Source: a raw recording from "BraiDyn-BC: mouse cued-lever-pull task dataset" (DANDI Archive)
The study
25 water-restricted, head-fixed mice learned over 15 sessions to pull a lever with the right forelimb within 1 s of a tone and hold it for water, during wide-field cortical calcium imaging. The collection was made to relate cortex-wide activity to movement and learning.

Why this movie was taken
It is one unselected excerpt, possibly uneventful, from training day 1 of an awake female VGluT1-Cre::Ai162 mouse, 92 days old. GCaMP6s in excitatory neurons reports population calcium, not single cells, through intact skull. Olfactory bulbs at top, visual cortex at bottom, left hemisphere on left. Left panel: blue-excited fluorescence, fixed contrast. Right: blue minus violet dF/F against each pixel's 25th percentile in the clip, -12.6% (black) to +35.1% (white); some blood-flow signal may remain on vessels. Clip 0 to 59.4 s, 199 frames about 0.3 s apart, each averaging 9 raw frames, so faster changes are blurred. Scale not recorded. Tones (0.2 s): 3.8, 8.5, 13.4, 18.0, 22.6, 27.2, 32.0, 36.6, 41.3, 46.7, 51.5, 55.8 s; no water given. Lever pulled 0.2, 36.9-37.4 (too short), 42.8 s; licks 37.0-37.3 s. Load-sensor movement was above session average in the 2 s bins from 0, 14, 24, 36 and 38 s.

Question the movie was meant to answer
Does cortical activity change around tones, lever pulls, licks and body movement, where and when, and what happens between them?

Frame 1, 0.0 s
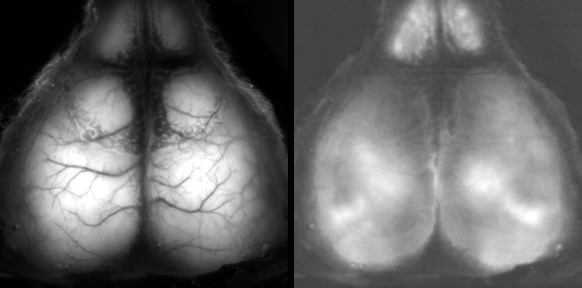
Excitatory neurons of the dorsal cortex and olfactory bulbs are being filmed through the intact skull. When they fire, calcium enters and GCaMP6s brightens, so each pixel sums many cell bodies, dendrites and axons. Frontal motor areas help plan and drive forelimb movement, the parietal somatosensory map receives touch and limb feedback, and visual cortex lies behind; callosal axons and shared arousal inputs tend to link the two sides. On day 1 the tone should have little learned meaning, so the clip can test whether cortex follows sound, movement or its own spontaneous rhythm.

The cortex starts active rather than at rest. Calcium is high on both sides in medial parietal cortex, probably limb and trunk somatosensory areas, and in a posterolateral patch near the back of barrel cortex, while medial frontal cortex is lower. The olfactory bulbs are also strongly raised, perhaps with sniffing. No tone has played in the clip; the mouse is moving more than average in this bin and pulls the lever at 0.2 s. Body movement and its sensory feedback could explain the pattern, but GCaMP6s decays slowly, so some of the signal probably predates the pull. The bright midline seam follows the large sinus and may be residual blood-flow signal.

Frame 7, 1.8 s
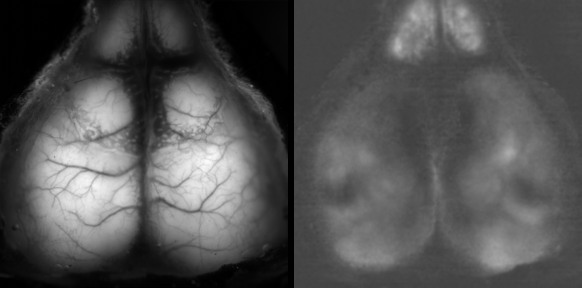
The parietal somatosensory response peaks around the lever pull and then fades, as if a movement-linked volley of firing has ended. Calcium in the medial parietal patches climbs slightly to its highest at 0.3-0.6 s, is falling by 0.9 s, and is below a third of its peak by 1.8 s. Neurons probably stopped firing strongly early on, since GCaMP6s takes around a second to clear. Both hemispheres rise and fall together, which suits whole-body movement or shared arousal. However, the focus just anterolateral to these patches, probably forelimb cortex, stays higher on the left through 0.9 s, the side that should receive feedback from the pulling right forelimb.

The decline is uneven. Anterolateral frontal cortex and the right forelimb focus dip near 0.6 s and rise again by 1.2-1.5 s, and the foci end brighter on the right, while medial frontal cortex is low and barrel cortex sinks below its surroundings. Posterior visual cortex keeps a moderate signal. The olfactory bulbs peak later, at about 0.6-0.9 s, and have only halved by 1.8 s, so their drive is at least partly separate, perhaps continued sniffing. No tone has played, so sound is not the cause.

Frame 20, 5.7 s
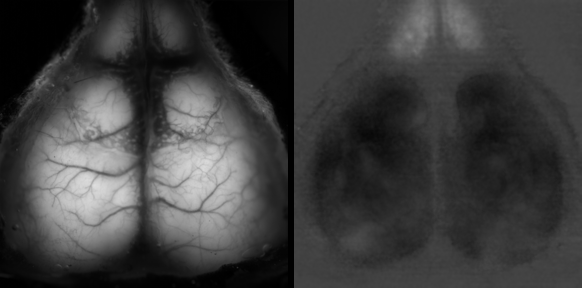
Excitatory neurons across both hemispheres fire together soon after the first tone, then quieten together. Before it, activity is already fluctuating: calcium falls below baseline in medial frontal and central barrel cortex by 2.4 s, partly recovers at 3.0 s and sinks again by 3.6 s along a band joining them, while visual cortex stays raised. The tone plays at 3.8 s. Retrosplenial cortex beside the posterior midline brightens first, at 3.9-4.2 s. By 4.5 s calcium is up almost everywhere, most in lateral parietal cortex, including the barrel area that had been lowest, and slightly more on the right.

There is no pull and no above-average movement bin here, so sound-triggered arousal, perhaps with small whisker or face movements, is plausible; in other mice such movements predict the response of visual cortex to sound (PMC9905016). A spontaneous wave that happened to follow the tone is also possible from one trial. The rise spreads far beyond auditory cortex.

By 5.1 s calcium is falling, and by 5.7 s most cortex is below baseline, probably a shared lull in firing. The olfactory bulbs, which had faded to a low near 3.9 s, rise again to more than twice that level by 4.8-5.1 s and then decline slowly, perhaps because the tone prompted sniffing.

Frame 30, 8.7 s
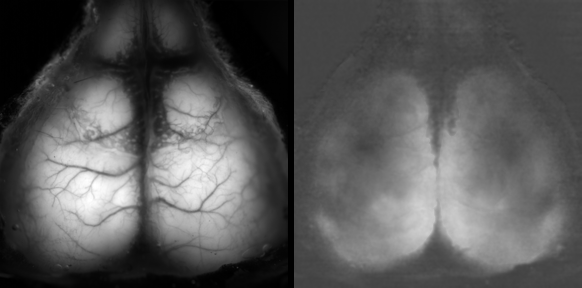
The cortex comes out of its shared lull without a tone, then activity jumps in posterior midline areas just after the second tone. By 6.3 s calcium is back near baseline with small posterolateral foci on both sides, and by 6.6 s frontal and lateral cortex are raised while visual cortex lags. From 7.2 to 8.1 s a moderate, patchy state persists, with central somatosensory areas lower. With no pull or above-average movement bin, this looks like internally generated activity or a change in arousal.

Retrosplenial cortex is only mildly raised at 8.1-8.4 s, and a slight rise in right visual cortex at 8.1 s has faded by 8.4 s. Then, within 0.3 s of the tone at 8.5 s, retrosplenial calcium roughly triples on both sides, with medial visual cortex and a posterolateral rim that may include auditory or temporal cortex. Retrosplenial cortex also led the rise after the first tone, so sound, or the arousal it causes, is a good candidate; lateral parietal cortex has not yet followed. The olfactory bulbs return to near baseline as cortex recovers, so their drive, perhaps sniffing, has eased.

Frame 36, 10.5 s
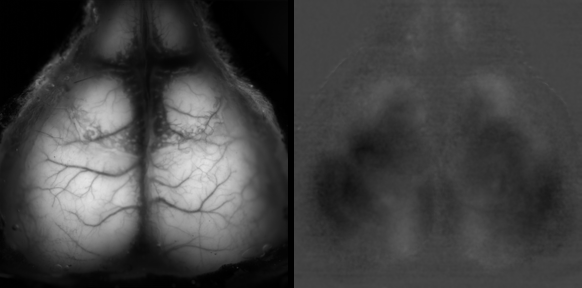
The excitatory population repeats the sequence seen after the first tone: a retrosplenial rise, broad activity, a right-biased lateral parietal peak, then a shared lull. By 9.0 s, half a second after the tone, activity has spread from the posterior midline into previously low somatosensory cortex. A patch in right lateral parietal cortex, probably barrel cortex, is strong at 9.0-9.6 s, while its left counterpart stays weaker; both visual areas remain raised.

Two similar sequences with the same posterior midline start strengthen the case for tone-evoked arousal, perhaps with whisking or left-sided whisker contact, although no pull or above-average movement bin occurs here. Two trials cannot exclude a spontaneous rhythm that happened to fit the tones.

Calcium drops quickly after 9.6 s, going below baseline first in left lateral cortex, then on both sides by 10.5 s, while anterolateral frontal and medial visual cortex are spared. The olfactory bulbs rise modestly around 9.6-9.9 s, after the cortex, perhaps with sniffing.

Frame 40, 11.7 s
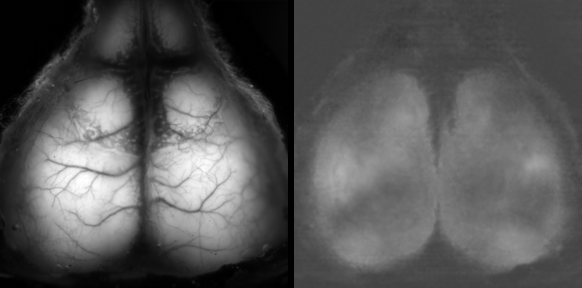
The excitatory population bottoms out and then rebounds from front to back, with no tone or pull and no above-average movement bin to explain it. At 10.8 s nearly the whole cortex is below baseline, except for paired strips in medial visual cortex. By 11.1 s calcium has risen in frontal motor and lateral somatosensory cortex on both sides, while visual and retrosplenial areas remain low.

The active zone strengthens by 11.4 s, more on the left, but its oblique posterior edge barely moves. Posterior cortex then rises by 11.7 s, with lateral visual foci ahead of the parietal band in between. This suggests areas joining in turn rather than one smoothly travelling wave, though 0.3 s averaging could hide fast spread.

The recovery near 6.6 s had the same frontal-first order, so this is probably an internal rhythm of shared silence and re-activation; large, slow, widely shared fluctuations are known from quiet mice (PMC6331430). It differs from the rises after both tones, which began at the posterior midline, so the two may have different triggers. The olfactory bulbs stay near or slightly below baseline and do not join in.

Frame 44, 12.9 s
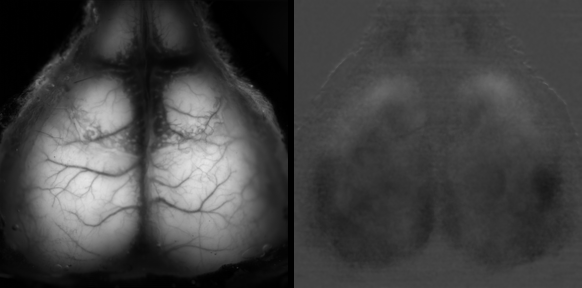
The excitatory population shuts down again, and the silence, like the earlier rebounds, starts at the front. At 12.0 s calcium drops below baseline in anterolateral frontal cortex on both sides, more on the right, while lateral visual cortex is still rising to its peak. The rest falls by 12.3 s. By 12.6 s the low zone has reached lateral somatosensory cortex, with a left barrel-area patch outlasting its neighbours, and by 12.9 s it covers parietal, visual and retrosplenial cortex. Anterolateral frontal cortex is by then already active again on both sides.

This frontal rise comes before the 13.4 s tone, with no pull or above-average movement bin, so neither explains it. The similar low states at 10.8 and 12.9 s suggest a cycle of roughly 2 s. Frontal cortex probably leads in both silence and firing, through cortico-cortical or thalamic links, as in slow waves known from quiet or drowsy animals. Residual blood-flow signal could deepen the trough. The olfactory bulbs stay slightly below baseline and do not follow the frontal recovery.

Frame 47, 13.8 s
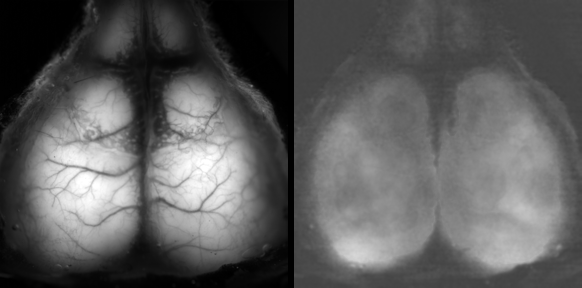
The excitatory population leaves its trough and becomes active across both hemispheres, starting in frontal cortex before the tone. At 13.2 s, an average that ends just after tone onset, activity has spread from anterolateral frontal cortex to medial frontal areas, and medial visual and retrosplenial cortex begin to rise too, while barrel cortex and right lateral visual cortex stay low. Two separated zones recovering before the area between them argue against one front-to-back wave; long-range cortical or thalamic links could recruit both.

The tone plays at 13.4 s. By 13.5 s retrosplenial cortex has jumped on both sides and visual cortex is strongly raised, especially at the left posterior edge, the third fast posterior rise after a tone. By 13.8 s lateral parietal cortex has joined, with a bright focus on the right near the back of barrel cortex. This is also the third right-biased lateral parietal rise, so sound may boost an upswing already under way. Above-average movement is logged in the bin from 14 s, so preparation or small early movements could also contribute. The olfactory bulbs rise only at 13.8 s, after cortex, perhaps with sniffing as arousal increases.

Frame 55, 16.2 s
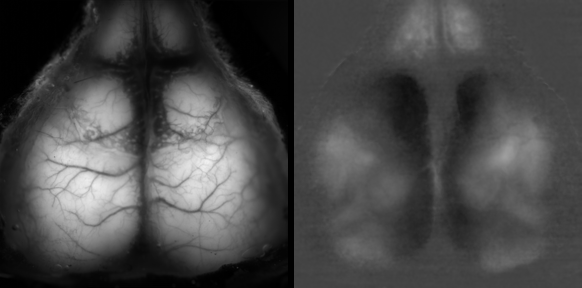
The mouse leaves the cycle of shared silence and activation for a sustained, spatially sorted state during the above-average movement bin from 14 s. Somatosensory neurons stay active while medial cortex falls quiet. At 14.1 s calcium is broadly high in lateral and visual cortex, with the right focus near the back of barrel cortex still strong. By 14.7 s a brighter focus, probably forelimb or anterior whisker cortex, has taken over on the right and lasts to 15.9 s; its left counterpart is weaker, the reverse of the left bias during the opening pull. With no pull now, left limb or whisker movement is a possible source.

Medial parietal patches, probably limb and trunk areas, stand out by 15.3-15.9 s as medial frontal and retrosplenial cortex darken. The olfactory bulbs rise clearly by 14.7 s, to about half their opening level, perhaps with sniffing. The pattern shares parts with the opening one but has a different balance: forelimb and barrel cortex dominate and the medial patches are only half as active, so the map probably depends on which body parts move. The medial frontal drop is as large without blood-flow correction, so reduced firing is its likely cause. By 16.2 s the somatosensory signal is fading.

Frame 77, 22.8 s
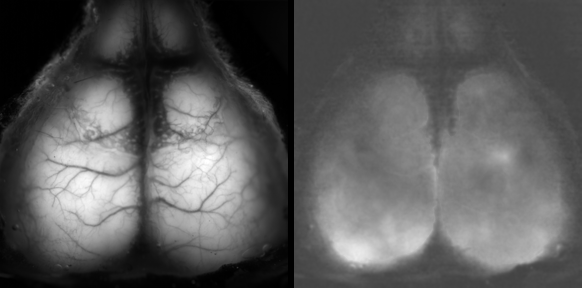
The movement-linked state ends in a near-global silence at 16.8 s, and the population returns to shared cycles. By 17.4 s frontal motor cortex remains deeply low on both sides, ending at an oblique posterior edge, while most parietal and visual cortex is only slightly low. A similar edge bounded the active frontal zone at 11.4 s, so this territory probably switches as a unit, although by 17.7 s much of the frontal depth comes from the blood-flow correction. The olfactory bulbs fade too, perhaps as sniffing eases.

After the 18.0 s tone, cortex rises briefly. Retrosplenial cortex and the right forelimb or anterior whisker focus are up by 18.3 s, and right-biased lateral parietal patches peak modestly at 18.6 s, a smaller version of the earlier post-tone sequence. By 19.8 s both hemispheres are low again.

Anterolateral frontal cortex recovers first at 20.1 s and activity is broad by 21.3-21.6 s, with paired posterolateral foci and then strong left visual cortex at 21.9 s, before the 22.6 s tone and without a pull or logged above-average movement. This favours an internal upswing. The right forelimb focus also reappears before the tone. By 22.8 s, just after it, retrosplenial and visual cortex rise again, left visual cortex most.

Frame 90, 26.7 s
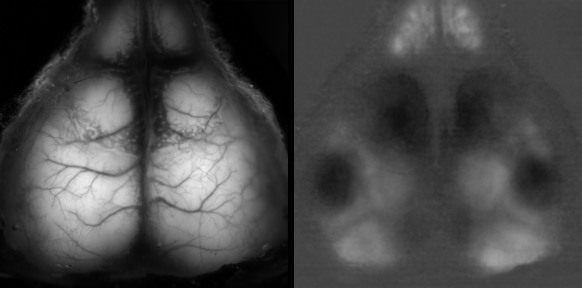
The excitatory population switches into the movement-linked state again. The right-sided focus, probably forelimb or anterior whisker cortex, strengthens sharply by 23.4 s, before the above-average movement bin from 24 s. It was faintly present before the tone, so sound-triggered arousal, preparation or small early movements could have amplified it. By 24.0-24.6 s its left counterpart and anterolateral frontal cortex are strongly active too, while the back of medial frontal cortex stays lower and starts to decline. No pull occurs, so body, face or whisker movement is the likelier drive; the right side is again the stronger, unlike during the opening pull.

The olfactory bulbs rise a little at 23.1 s, after the tone, then strongly from 24.6 s to a peak at 26.1 s, after cortex, perhaps with sniffing. By 25.5-26.1 s activity is concentrated in medial parietal limb and trunk areas, and by 26.7 s these are fading while visual cortex stays raised. Medial frontal and central barrel cortex sink below baseline on both sides, probably through reduced firing, since the uncorrected signal falls too. The third such state supports a repeatable link with movement, first forelimb and then limb-and-trunk areas this time.

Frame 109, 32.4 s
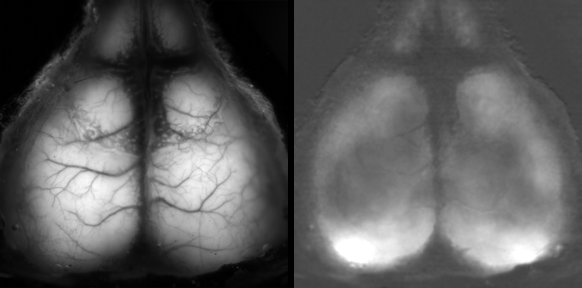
The excitatory population drops out of the movement-linked state into a deep shared silence, then re-activates mainly from the front. The 27.2 s tone interrupts this only slightly: retrosplenial cortex returns to near baseline by 27.3-27.6 s and frontal and barrel cortex become less low, then the fall resumes. By 28.2-28.5 s nearly all cortex is below baseline, deepest in barrel cortex, and the olfactory bulbs have sunk too. The uncorrected signal falls much less, so blood-flow correction contributes to this depth.

A partial recovery at 28.8 s includes frontal, right medial parietal and retrosplenial cortex. Lateral and visual cortex then sink again by 30.0 s while anterolateral frontal cortex stays up longest, re-brightens at 30.3 s and leads a broad upswing by 30.6 s. No tone, pull or above-average movement bin explains it, so it is probably internal.

Activity partly subsides by 31.5 s, leaving medial visual areas and a left posterolateral focus raised. Visual and retrosplenial cortex surge at 31.8 s, an average that only its last part shares with the 32.0 s tone. By 32.4 s visual cortex fires very strongly on both sides, most on the left, and right barrel cortex rises well above the left. Sound or arousal may therefore amplify a posterior upswing already under way; the differing responses to these two tones suggest that ongoing cortical state matters.

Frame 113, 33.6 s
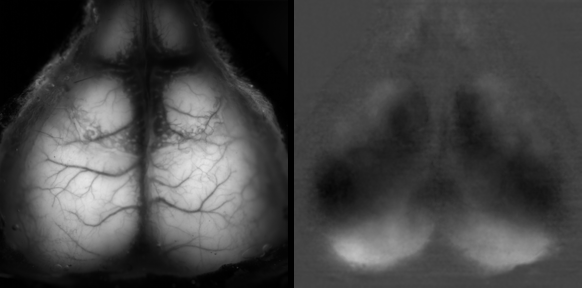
The excitatory population falls silent again within about a second of the post-tone peak, but visual cortex stays active. Barrel cortex, already low on the left at 32.7 s and fading on the right from its post-tone rise, darkens on both sides. By 33.6 s a deep low band joins it to medial frontal cortex, with the front of retrosplenial cortex low too. The same band appeared at 3.6 s and its two ends at 26.7 s, so these areas probably tend to lose drive together, although delayed blood flow could deepen the drop.

Visual cortex fades from its peak until 33.3 s, then holds at a moderate level. Slow GCaMP6s decay could explain the early part of this, but the plateau suggests some continued firing. Anterolateral frontal cortex dims, briefly re-brightens at 33.3 s, more on the right, and fades again.

The right-sided barrel rise was brief and smaller relative to visual cortex than after the first three tones, so the lateral response is not fixed. The olfactory bulbs peak near 32.7 s and have almost faded by 33.6 s, following cortex more closely than before, perhaps through a short bout of sniffing.

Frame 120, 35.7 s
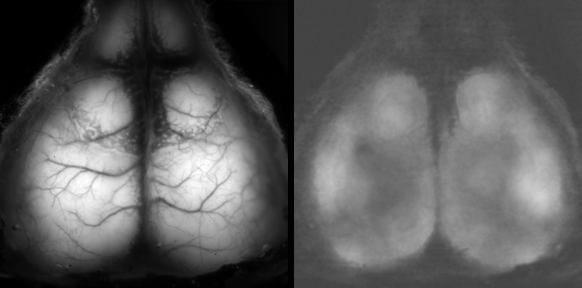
The excitatory population leaves its shared silence from the front again, this time recruiting cortex along the lateral margin. Anterolateral frontal cortex brightens on both sides at 33.9 s while barrel cortex is still deeply low. By 34.2 s the active band reaches lateral somatosensory cortex as visual cortex fades, and by 34.8 s the previously silent medial frontal and lateral barrel areas are active, with medial parietal limb and trunk cortex left low. This order suggests spread through neighbouring cortico-cortical connections, although staggered thalamic drive could look the same.

Activity dips at 35.1 s, when the olfactory bulbs fall below baseline, then a second upswing lifts almost all cortex by 35.7 s, including retrosplenial and visual areas. The strongest site is right lateral parietal cortex. This right-biased peak arises more than 3 s after the last tone and before the next, so it does not require sound. Preparation or small movements before the above-average bin at 36 s could contribute, but an internal rhythm remains plausible.

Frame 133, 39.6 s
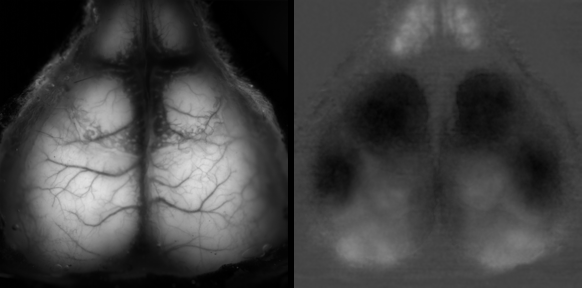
The mouse's tone, lever pull and licks are followed by another strong movement-linked state. The lateral parietal upswing is already fading at 36.3 s, while a faint right medial parietal focus, probably limb or trunk cortex, appears before the tone at 36.6 s and the pull at 36.9 s; earlier body movement in this above-average bin could drive it. At 36.9 s most cortex is only moderately active, so no large tone response has yet developed.

By 37.5-37.8 s medial parietal neurons are strongly active on both sides, with bands reaching forelimb and face cortex, while medial frontal and central barrel areas are lower. The symmetric patches suit posture and whole-body feedback, but the forelimb band is stronger on the left from 37.2 to 38.7 s, as during the opening pull and opposite to the two bouts without a pull, so feedback from the right forelimb probably adds to it. Tone, pull and licking fall too close together to separate fully. The olfactory bulbs peak later, around 38.4-39.0 s, perhaps with sniffing.

As parietal activity fades, visual cortex stays raised, but frontal and barrel cortex are deeply low by 39.6 s, mainly through reduced firing, since the uncorrected signal falls almost as far.

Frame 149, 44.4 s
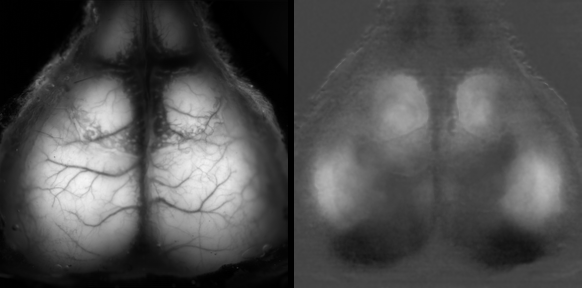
The excitatory population drops to one of its deepest silences after the movement bout, then escapes it within about 0.6 s. At 40.5 s a very low band joins frontal motor to barrel cortex on both sides, though blood-flow correction supplies about half its depth, and the olfactory bulbs have faded. By 41.1 s, before the 41.3 s tone, most cortex is near baseline, too fast a rebound for slow blood flow alone. Left posterolateral and right visual cortex are raised while right frontal-parietal cortex stays low, so silence need not end frontally.

After the tone, nearly all cortex rises moderately at 41.7 s, including retrosplenial cortex, and most of this has faded by 42.0-42.3 s. The 42.8 s pull is followed by only a small, brief parietal rise at 42.9-43.2 s, a streak through probable forelimb and medial parietal cortex that is stronger on the left, as feedback from the right forelimb would predict. With no above-average movement bin, this suggests that body movement or licking, more than the pull, drove the strong parietal response near 37.8 s.

By 44.4 s medial frontal and barrel cortex fire strongly together while visual cortex falls, nearly inverting the 39.6 s map. These reciprocally connected areas probably share drive, perhaps from whisking or an internal upswing.

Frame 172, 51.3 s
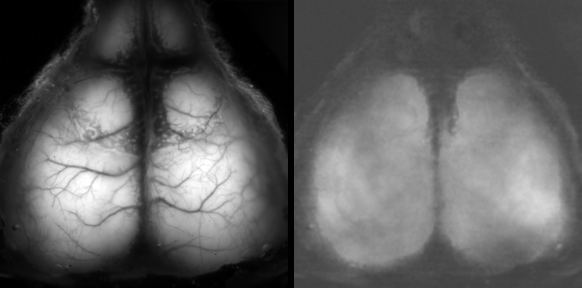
The excitatory population completes another cycle of broad activity, partial silence and re-activation, with no pull or above-average movement bin to drive it. From medial frontal and barrel cortex, activity has extended by 45.6 s along the lateral margin and into parietal cortex, with visual cortex recovering last; neighbouring cortico-cortical connections probably contribute.

Barrel and frontal signals ease by 46.2 s and begin to rise again at 46.5 s. After the 46.7 s tone the rise becomes brief and nearly global at 47.1 s, with retrosplenial cortex raised and visual cortex jumping on both sides, so the tone probably boosts an upswing already begun. Most of it has faded by 47.7 s, and at 48.0 s a right visual focus outlasts it.

By 48.9 s retrosplenial cortex is deeply low and visual cortex is below baseline, more on the left, but an anterolateral frontal-to-somatosensory band stays active. Barrel cortex re-brightens with medial frontal cortex at 49.2 s. The frontal band dominates again until 50.1 s, and silence can therefore be regional. By 51.3 s nearly all cortex is active, with a right-biased lateral parietal peak essentially before the 51.5 s tone, further evidence that this pattern can arise internally. The olfactory bulbs stay near baseline, unlike in movement bouts.

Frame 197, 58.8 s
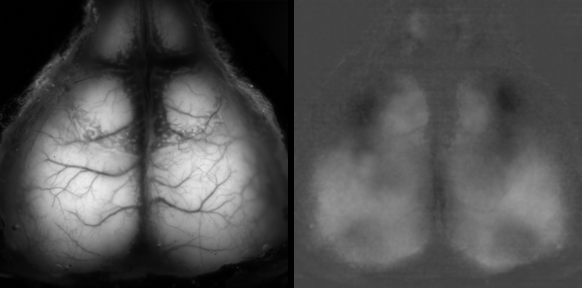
The excitatory population moves from a limb-area pattern to a strong split between active posterior and silent frontal cortex. Visual cortex rises on both sides at 51.6 s, just after the 51.5 s tone. By 52.5 s broad activity has shrunk to medial parietal patches, probably limb and trunk areas, with visual cortex moderately raised. The patches weaken and return by 53.4-53.7 s while retrosplenial cortex is low. With no above-average movement bin or pull, and quiet olfactory bulbs, they show that this pattern does not require large body movement; small postural adjustments or internal drive may suffice.

Both hemispheres are broadly active again by 55.2 s, before the 55.8 s tone. In the 0.3 s from the tone, activity reaches a cortex-wide peak with visual and posterolateral cortex jumping; these areas surge again by 56.4 s and remain very high at 57.6 s, as after the 32.0 s tone, so sound or arousal may amplify an existing upswing. Anterolateral frontal cortex meanwhile falls far below baseline, again silencing before posterior areas; the uncorrected signal falls as far, so this is probably reduced firing. By 58.8 s the posterior signal has faded, most in central visual cortex, while medial frontal cortex stays mildly active beside the frontal troughs.

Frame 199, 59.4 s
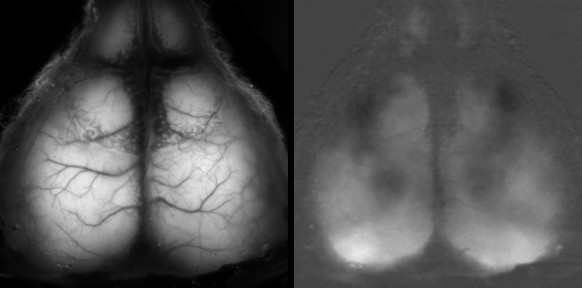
Excitatory neurons in visual cortex re-activate on both sides as the clip ends, following a brief rise farther forward. At 59.1 s calcium climbs in lateral parietal and medial frontal cortex. By 59.4 s both have eased, while posterior visual cortex, low in its centre at 58.8 s, has become the most active area, especially on the left. Cortico-cortical links may pass activity backward, but staggered thalamic drive or a visual input could produce the same order.

The last tone was over 3 s earlier, with no pull or above-average movement bin. This left-biased visual surge therefore does not need sound, so visual surges alone cannot be taken as tone responses. Medial parietal patches, probably limb and trunk areas, stay relatively low, opposite to the movement-linked pattern; anterolateral frontal cortex also remains quiet. The olfactory bulbs stay near baseline.

Across the clip, movement bouts recruited related limb maps and the bulbs. Tones were usually followed within about 0.6 s by a retrosplenial and visual rise, variable in size and often added to an upswing already under way, and internal activity cycles probably filled the intervals.

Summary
Excitatory cortical neurons on both sides alternated between shared firing and shared quiet, linked probably by callosal, cortico-cortical and thalamic pathways. GCaMP6s summed this activity with slow decay. Near-global lows at 5.7, 10.8, 16.8, 19.8, 28.2 and 40.5 s were followed by re-activation, often beginning in frontal cortex, without needing a tone or pull.

Movement bouts replaced this cycle with related sorted maps. Medial parietal limb and trunk areas dominated around 0-1, 25.5-26 and 37-39 s, and forelimb or anterior whisker areas around 14-16 and 24-25 s; the olfactory bulbs rose each time and medial frontal cortex fell as bouts progressed. Bouts were followed by quiet: by 39.6 s frontal and barrel cortex were far below baseline while visual cortex stayed raised, and most areas had recovered by 41.1 s.

Later, internal cycles resumed, with regional silence at 48.9 s, a limb-area pattern without logged above-average movement at 52.5-53.7 s, and visual surges at 56.4-57.6 and 59.4 s.

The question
Partly. Movement has the clearest correlate: parietal, forelimb and bulb activity at 0.0-0.6, 14.7-15.9, 24.0-26.1 and 37.8-39.0 s, although some foci preceded the logged bins.

Tones had a modest but repeated correlate. Retrosplenial calcium rose by about 8% on average within 0.6 s, more than at any of 184 shifted alignments, and visual cortex rose too. It was almost absent at 27.2 s, and an upswing had often begun earlier. Later steps varied: right-biased lateral parietal peaks (4.5, 9.3, 13.8, 18.6 s) or visual surges (32.4, 56.4 s), and similar patterns appeared without a recent tone (35.7, 51.3, 59.4 s). Small sound-evoked movements, which predict visual cortical responses to sound in other mice (PMC9905016), were not measured here.

The forelimb area was more active on the left around all three right-forelimb pulls, but only slightly after the isolated pull at 42.8 s, and more on the right in the two bouts without a pull. Licks overlapped movement and a tone. Between events, activity cycled (10.5-12.9 s). Trial averaging with face video is needed.

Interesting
1. The olfactory bulbs followed the load sensor more closely than any cortical area measured (r = 0.83 across 2 s bins; 0.71 without the first), with all four bouts, usually 0.3-0.6 s after parietal cortex. They also rose after the tones at 3.8 and 32.0 s, but largely stayed out of the internal cycles. Sniffing, which shapes bulb output activity in awake mice (PMC3610170), probably drives them. I am moderately sure of the pattern, less of the cause. Record nasal airflow and block one nostril.

2. Frontal cortex often changed first, in both activation (11.1, 20.1, 30.3, 33.9 s) and silence (12.0, 57.3 s), and stopped at an oblique posterior edge (11.4, 17.4 s). Rises after tones instead often included retrosplenial cortex early, so the two may have different triggers. Confidence is moderate, since 41.1 s was an exception. Align the map to an atlas, image faster with pupil tracking, and silence frontal cortex or motor thalamus.

3. Medial frontal and barrel cortex rose and fell together (r = 0.80), sinking after movement (26.7, 39.6 s) and firing together at 44.4 s. This could reflect shared whisker-related drive and post-movement inhibition. Uncorrected fluorescence fell nearly as far at 39.6 s, but only about half as far at 40.5 s, so blood flow complicates the deepest lows. Confidence is moderate for the coupling, low for the cause. Compare GFP control mice, whisker video and electrode recordings.

